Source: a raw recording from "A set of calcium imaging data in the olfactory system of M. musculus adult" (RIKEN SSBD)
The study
In vivo two-photon GCaMP imaging of sensory neuron cell bodies, their axon terminals in olfactory bulb glomeruli, and mitral/tufted cells, comparing activity during nasal airflow and during odors at several dilutions.

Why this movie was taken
It is one trial of a concentration series with mixtures labelled for benzaldehyde and valeraldehyde. This one is the blank (no odor, inferred from the file name), a comparison for the odor trials. The mouse is living and tracheotomized, with artificial sniffing at one cycle per 0.6 s (inferred). GCaMP3 (brighter when calcium rises) is in mitral/tufted cells, probably dendrites in glomeruli (inferred). Both panels show the same 509 x 24 µm strip, 0.66 µm per pixel. Top: gray fluorescence. Bottom: dF/F against the mean of 48-53 s, blurred by 4 µm; black no change, red +30%, yellow +80%, white +150% or more, blue -25%, cyan -50%. The 207 frames, 0.106 s apart, each average 3 scans and cover 48.0-69.8 s of a 73 s recording. No stimulus or breathing trace exists; odor onset near 55 s is inferred from sampled odor trials. No motion or bleaching correction; detector offset not subtracted.

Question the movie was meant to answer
Does fluorescence along the strip change over time in a trial without odor, and if so where and when?

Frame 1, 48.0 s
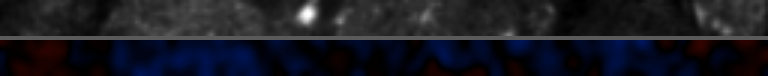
The strip probably crosses several glomeruli of the olfactory bulb, where mitral and tufted cells spread their dendritic tufts to receive sensory axons. Known wiring brings axons carrying one receptor type together in each glomerulus. Their glutamate excites the tufts, while periglomerular and other local interneurons restrain both the axons and the tufts. Calcium entering through synaptic receptors and voltage-gated channels brightens GCaMP3, so the signal reports dendritic drive with a lag rather than single spikes.

Airflow alone can matter: many sensory neurons are known to respond to the pressure of a sniff, and mitral/tufted activity often follows the breathing rhythm. This blank trial asks how much activity arises from artificial sniffing and ongoing circuit activity without odor.

At present the tufts sit near resting calcium. Broad, finely textured domains look like neuropil packed with dendrites, separated by dim gaps that may be interglomerular tissue or vessels. The compact bright body beside the largest domain is only about 3-4 µm across, too small for a mitral or tufted soma (10 µm or more, PMC11881907), so it is more likely a thick dendrite or other process rich in indicator. That large domain lies slightly below its own average and a few patches slightly above, which could be a phase of the sniff cycle, spontaneous fluctuation or noise; one frame cannot separate them.

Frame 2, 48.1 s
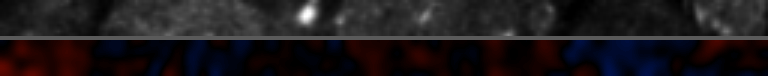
The tufts in the large domain return to about their own average within one frame, and those in the domain at the near end of the strip, on the far side of the large one from the compact bright body, rise slightly above theirs. The dim stretch toward the opposite end stays a little below. The tufts therefore do not all sit at the same level, though most of the strip shifts upward together.

A sniff could do this: airflow-driven axons would release glutamate onto many tufts at once, more strongly in some glomeruli than others, and a tenth of a second is enough for GCaMP3 to begin brightening. But the change is small, close to the flicker expected between frames, and slight tissue movement from pulse or breathing could also shift a broad area together. The patches are wider than the blur, which makes independent pixel noise a poor sole explanation. Repetition every 0.6 s would favour sniffing; this single step cannot.

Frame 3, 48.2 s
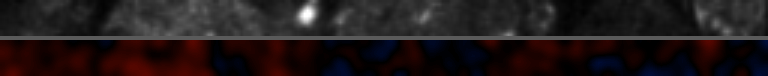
The tufts in the large domain continue upward, having gone from below their average at 48.0 s, to about average, to slightly above it now. The rise is well under 30% and uneven: it is clearest in the half facing the near-end domain, while part of the half toward the compact bright body stays flat or slightly low. Tufts at the near end hold their small elevation or ease back, and those beyond the bright body are mixed, so the whole strip no longer shifts together.

That weakens a single strip-wide cause. Three ordered steps in one domain would fit the rising phase of a 0.6 s sniff, with airflow-driven axons probably releasing more glutamate there, and glomeruli are known to differ in sniff drive and phase. Yet each step is still flicker-sized, and a slight tissue shift could brighten the domain's border, so a sniff response remains a guess until it repeats.

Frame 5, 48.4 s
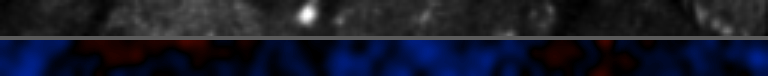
Calcium now appears to ebb in most tufts, but not in step. Those just beyond the bright body dip first, near-end tufts fall from above their average to below it, and the large domain stays raised longest before settling near average, with its side toward the near end still slightly high. The dips reach only about 5-10%.

This could be the falling phase of a sniff: as airflow drive wanes, axons would release less glutamate, periglomerular inhibition would hold the tufts down, and pumps would clear calcium. The large domain's rise and fall over about 0.4 s fits a 0.6 s cycle, and its lag could mean stronger or later drive.

The near end loses about 11% of its fluorescence in 0.2 s. GCaMP3 took about 0.2 s to decay in heart muscle cells (PMC4630588) and may be slower here, so clearance alone could do this only near its fast limit and from tufts that already hold some calcium at rest. A slight focus shift with pulse or breathing could contribute even though the bright body keeps its place. One swing does not establish a rhythm.

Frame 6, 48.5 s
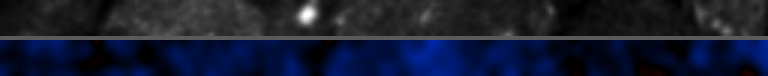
The low phase has now reached the large domain: its tufts, the last to stay raised, slip slightly below their average, while those in the domain beyond the bright body remain low and dip most near its middle. Near-end tufts already edge back toward average, and the dim stretch toward the opposite end is close to baseline. Most of the strip is therefore low together, but still by less than 25%.

Waning sniff drive is a reasonable guess: with less glutamate arriving from the axons, calcium extrusion would outpace entry. The large domain has gone from low at 48.0 s to high and back to low in about 0.5 s, close to one 0.6 s cycle, but a single low-high-low swing could still be chance. The bright body and its surroundings stay near baseline, which argues against a sizeable sideways shift, though not a small focus change. A renewed rise in the same domain over the next few frames would strengthen the sniff reading.

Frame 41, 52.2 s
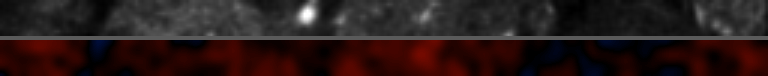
The tufts are still cycling around nearly the same resting calcium; averaged over a cycle it has crept up by no more than about 6% since 48.5 s. Most domains are now high where they were low, mainly because the cycle is at another phase, and the swings stay within about 10% of resting. Just before this frame, tufts were high, fell below average over 0.2-0.3 s, then rebounded within one frame. The highs recur every 0.60 s, the expected sniff period, in every domain, so chance no longer explains them.

The order recurs too: tufts beyond the bright body and at the near end run just under 0.1 s ahead of the large domain, while the dim stretch tends to peak later and is now mixed as its neighbours rise. Sniff-driven axons could probably excite glomeruli at different phases; in other mice, sensory terminals and many tufted cells lock to the sniff without odor, with differing peak times (PMC7378796). Rhythmic movement is a weaker alternative: the tissue slides sideways by less than 0.1 µm per cycle, too little for these swings, and the bright body's core varies by only about 1%. A small focus change cannot be excluded, and without a breathing trace the rhythm cannot be tied directly to airflow.

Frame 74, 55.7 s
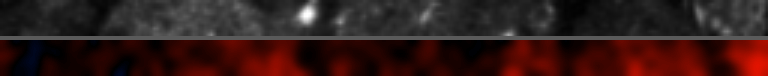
The tufts still rise and fall with the cycle, but over this one their average level sits modestly above resting. Most domains climb from mixed or low values to a shared high near 55.4 s, and none falls back far below average by 55.7 s. The order seen earlier recurs: tufts beyond the bright body rise first and return nearest to baseline first, the large domain follows, and the dim stretch steps up by about 10% within one frame at 55.4 s and stays there, where earlier it had always fallen back. This consistency supports a regular difference in phase between glomeruli, which sniff-driven axons and local inhibition could produce.

The far-end domain averages about +16%, locally near +30%, but it had dipped a frame earlier, so that is not yet a sustained response. The odor trials of this series begin their jump at 55.1-55.6 s, so a blank-valve switch that altered airflow or carried trace odor fits this timing better than slow drift does, though no valve trace exists. The large domain's edge beside the steady bright body brightens most sharply, by more than the tiny sideways movement could produce. Later cycles must show whether the elevation lasts.

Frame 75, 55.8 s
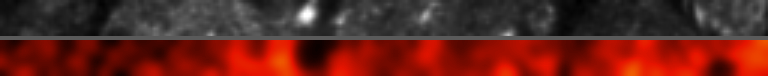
Calcium now appears to jump in tufts of nearly every domain at once, giving the strongest and broadest rise so far. Within one frame most domains gain 12-16%: the near end reaches about +13%, the large domain and the tufts beyond the bright body +18-19%, and the dim stretch and far end +27-28%. In the large domain the jump is strongest at the edge beside the bright body, about +35%, while the rest is only beginning to rise. The tufts beyond the bright body, which had fallen to near baseline, rejoin, so the usual stagger is not visible in this step.

Starting from an already raised level, this could be the next sniff adding drive before calcium has cleared, probably with stronger axonal glutamate release or less periglomerular inhibition. Changed airflow or trace odor from a blank-valve switch is possible but unproven.

The bright body's core stays within a few percent of baseline, which argues against a uniform gain in brightness. Added background light would favour dim tissue, yet the textured far-end domain rises strongly. Focus movement remains possible; persistence is untested.

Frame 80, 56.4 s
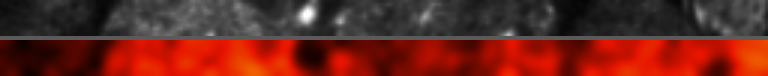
Calcium now builds in particular glomeruli on top of the strip-wide swing. The large domain's tufts climb to about +43% by 56.0 s, when they also look brighter in raw fluorescence, then ease to about +30% and level off. The dim stretch rises about a frame earlier, to about +47% at the same peak, and it and the far-end domain stay raised. Tufts beyond the bright body fall to about +8% by 56.3 s before a rebound, and near-end tufts return to resting before turning up again.

One 0.6 s cycle after 55.8 s, most of the large domain is higher than it was then, so calcium has probably outlasted the sniff. The elevation ends at domain borders and the bright body's core stays nearly flat, as expected if separate receptor inputs drive each glomerulus; focus change alone explains this poorly. Trace odor or altered airflow from a blank-valve switch could supply the drive, but neither is recorded.

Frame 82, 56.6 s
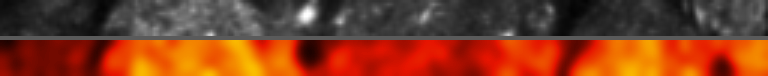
Another surge of calcium now adds to what the tufts had kept from the previous cycle. The large domain climbs through both steps, from about +31% to +53% on average and locally to +65%, above its 56.0 s peak, and its tufts brighten in raw fluorescence too. The dim stretch rises alongside it, also to about +53%, while the far-end domain gains less. Tufts beyond the bright body and at the near end jump within the first 0.1 s, to about +28% and +17%, then stop.

The recurrence after about 0.6 s fits sniff-paced axonal glutamate release. GCaMP3's slow decay would let cycles sum where drive is strong, while weaker drive or stronger periglomerular inhibition probably limits the other domains. The bright body's core gains less than 10% and the interglomerular gaps only about 10-20%, part of it spread from their neighbours by the blur, which argues against a general brightness gain. Such growth across sniffs resembles an odor response, so trace odor is plausible, but altered airflow remains possible.

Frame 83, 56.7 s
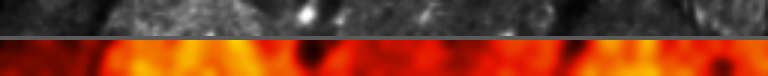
The strongly driven glomeruli now hold their calcium at the top of the surge while the weaker ones have stopped gaining. The large domain averages about +56% and the dim stretch about +52%, with only small local shifts. Tufts beyond the bright body crested at 56.5 s near +28% and have eased to about +25%, near-end tufts hold near +14%, and the far-end domain slips by about 5%.

The change within this single step is close to flicker, but the crest about 0.2 s before the large domain's repeats the earlier order. Continued axonal glutamate release, or simply GCaMP3's slow decay, could keep the large domain high. Shorter drive or earlier periglomerular inhibition would probably let the others stop sooner. The bright body's core remains near baseline, so a shared brightness change does not explain the contrast. Whether the plateau outlasts this sniff is still open.

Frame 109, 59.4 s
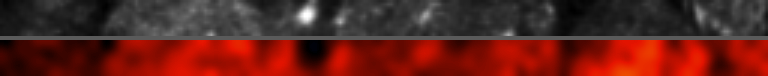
Calcium in the strongly driven glomeruli has fallen well below the 56.7 s plateau but has not returned to resting. Averaged over a cycle, the large domain has dropped from about +45% to +23% in two seconds. In the latest cycle its tufts peak near +30% and drop to about +16%. The dim stretch retains more, with a cycle average near +32% and peaks near +43%. Tufts beyond the bright body swing from about +18% to baseline and back, while near-end tufts dip below their average.

The added calcium is strongly paced: the large domain's cycle is about twice, and the dim stretch's about three times, as large as before 55 s, so each sniff probably delivers extra glutamate rather than one lasting input holding the tufts up. The elevation meanwhile wanes. Trace odor or changed airflow may be fading, or receptor adaptation and periglomerular inhibition may be reducing axonal release; the frames cannot separate these. Bleaching alone would not explain such unequal losses.

The phase order persists: tufts beyond the bright body decline first. A joint drop at 59.2 s and abrupt rebound at 59.4 s are quick for GCaMP3, so small focus movement may contribute, but sideways movement is too slight to do so.

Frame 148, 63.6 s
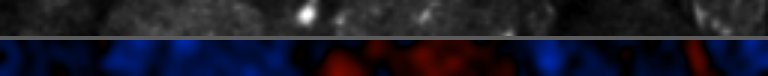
The added calcium has gone, and it ended fairly abruptly. The large domain still averaged about +23% and the dim stretch about +30% over each cycle at 60.5 s; the dim stretch began to fall near 60.8 s, the large domain only after 61.4 s, and both were back near resting by about 62.3 s. Since then the large domain's tufts swing from slightly above resting (63.1-63.2 s) to about 7% below it, and the dim stretch stays near resting with little rhythm. In the odor trials of this series the response also breaks off between about 61 and 62 s, so the blank rise probably followed the same valve timing, ending when trace odor or altered airflow ended; adaptation alone explains an abrupt end less well. About a second is ample for GCaMP3 to decay.

The tufts beyond the bright body now have the clearest rhythm, reaching about +15%, dipping to just below resting by 63.5 s and rising again at 63.6 s while the large domain is still low. They keep their lead, and the glomerulus with the strongest slow rise is not the one with the strongest cycle, so the two drives probably differ in strength between glomeruli. The opposite changes argue against uniform focus movement.

Bleaching or residual inhibition could explain the slight deficit. A narrow band at the far-end domain's border stays raised on average, more likely from slight tissue drift than calcium.

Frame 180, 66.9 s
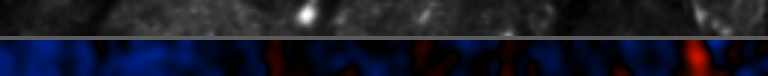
The tufts have settled back into sniff-paced cycling with no new build-up of calcium. Those beyond the bright body still swing most, from baseline at 66.4 s to about +10-12% at 66.6-66.7 s, near +18% in their middle, and back by 66.9 s. The large domain only climbs from about 8% below resting to near resting, then slips again, and the dim stretch barely exceeds its average.

The lead of the tufts beyond the bright body persists on the rise, averaging about 0.05 s, but this time they fall together with the large domain. Sniff-driven axons probably still excite them more strongly or earlier; small focus movement could add to the quick fall.

The large domain's average has stayed low, about 5% below resting, three seconds on. Bleaching, slow focus drift or lingering inhibition could each explain this, though the bright body's core has not faded, so uniform bleaching is unlikely. The far-end border band now swings with the sniff, from about baseline to +24%, around an average still raised by about 12%; the lasting part fits a tissue drift of about 0.1 µm, the swing does not.

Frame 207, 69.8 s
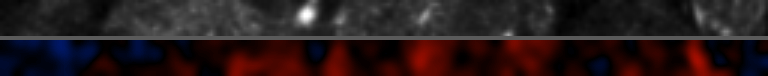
The tufts end the trial still cycling at the sniff pace, with no new build-up. From a broad high at 69.2-69.3 s, most domains drop below resting within one frame and reach their low by 69.5 s, the dim stretch one frame later. Tufts beyond the bright body recover first, at 69.6 s, and reach about +8%, with +13% in their middle; the large domain follows mainly on its side toward the bright body, and the dim stretch barely passes resting by 69.8 s. This order has lasted all trial, so glomeruli probably differ in timing of sniff drive. Near-end tufts keep the rhythm, but their average has sunk to about 7% below resting, which bleaching, focus drift or lingering inhibition could explain.

Movement is a weaker explanation for the cycle than it looks. The bright body's opposite flanks now differ in sign because the tissue has drifted by about 0.1 µm since the start, but both flanks rise and fall together within a cycle, and the body's core varies by only about 1%. The far-end border band combines such drift with the same sniff-paced swing as its neighbours. Small focus changes still cannot be excluded from the abrupt drop.

The 55-62 s rise, strongest in certain glomeruli and outlasting cycles, remains the best evidence of real calcium entry without intended odor; its trigger is unrecorded.

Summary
Mitral and tufted cells probably spread dendritic tufts through several glomeruli here. Known wiring gives each glomerulus glutamatergic axons of one receptor type, while local inhibitory neurons restrain axons and tufts; GCaMP3 reports the resulting calcium, smoothed and delayed. Throughout the trial every domain cycles with a period of 0.60 s, the expected sniff pace, mostly within 10% of resting before 55 s. Near 55.4 s they rose together, with a broad jump at 55.8 s. Calcium then accumulated over successive cycles in the large domain (about +56% at 56.7 s), dim stretch (about +53%) and far end (about +45% at its peak), while near-end tufts and those beyond the bright body gained less (about +17% and +28-30%). The sniff cycle itself grew two- to threefold in the large domain and dim stretch during the rise. By 59 s the cycle average had roughly halved in the large domain and then held near +23% until about 61.4 s, when it collapsed within a second; the dim stretch fell slightly earlier. From about 62.3 s only cycling remained, with the large domain slightly below resting. Sniff-driven glutamate release probably supplies most of the cycling. Sideways movement is under 0.1 µm per cycle, too small to produce it, though small focus changes cannot be excluded.

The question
Yes, fluorescence changes; the movie answers where and when clearly, but why only partly. Small 0.60 s swings run through the trial in all domains. A larger transient starts near 55.4 s, spreads at 55.8 s, is strongest in the large domain and dim stretch at 56.6-56.7 s, and ends at about 61-62 s. Its preference for particular domains, its survival across cycles and the nearly flat core of the bright body support real calcium entry. The odor trials of this series rise at 55.1-55.6 s and break off at about 61-62 s, so the blank rise very probably follows the same valve timing, through trace odor or altered airflow; neither was recorded. It is not simply a weak copy of those odor responses: the tufts beyond the bright body gained about 20% here but stayed flat or fell in all four odor trials examined. Without a breathing trace or focus control, small focus contributions to the swings cannot be removed.

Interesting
1. Tufts beyond the bright body and at the near end lead the large domain by about 0.05-0.1 s, and the dim stretch usually lags by about 0.03-0.05 s outside the rise. The order of the tufts beyond the bright body, large domain and dim stretch recurs before odor in the four odor trials, with smaller leads. Glomeruli may differ in sniff latency, as reported for tufted and mitral cells in other mice (PMC7378796). Confidence is high for the order, moderate for its cause. Test: record airflow, vary the sniff period, and add a calcium-insensitive reference fluorophore.

2. The dim stretch cycles by only about 3% either way at rest but about 10% during the rise, so the extra drive appears to arrive sniff by sniff. Tufts beyond the bright body cycle strongly all along yet build little. Airflow-driven and added drive may have different strengths in different glomeruli. Confidence is moderate; uncorrected offset and baseline weaken amplitude comparisons. Test: compare clean-air valve switches, no switches and very dilute odors while imaging axon terminals, then block periglomerular inhibition locally.

3. The large domain averages about 3-5% below resting from 63.5 to 67 s, and near-end tufts sink to about 7% below by 69 s, while the bright body's core does not fade. Lingering inhibition or receptor adaptation could outlast the drive, but local bleaching or focus drift could mimic this. Confidence is low. Test: repeat without a valve switch, follow recovery longer, and block GABA receptors.

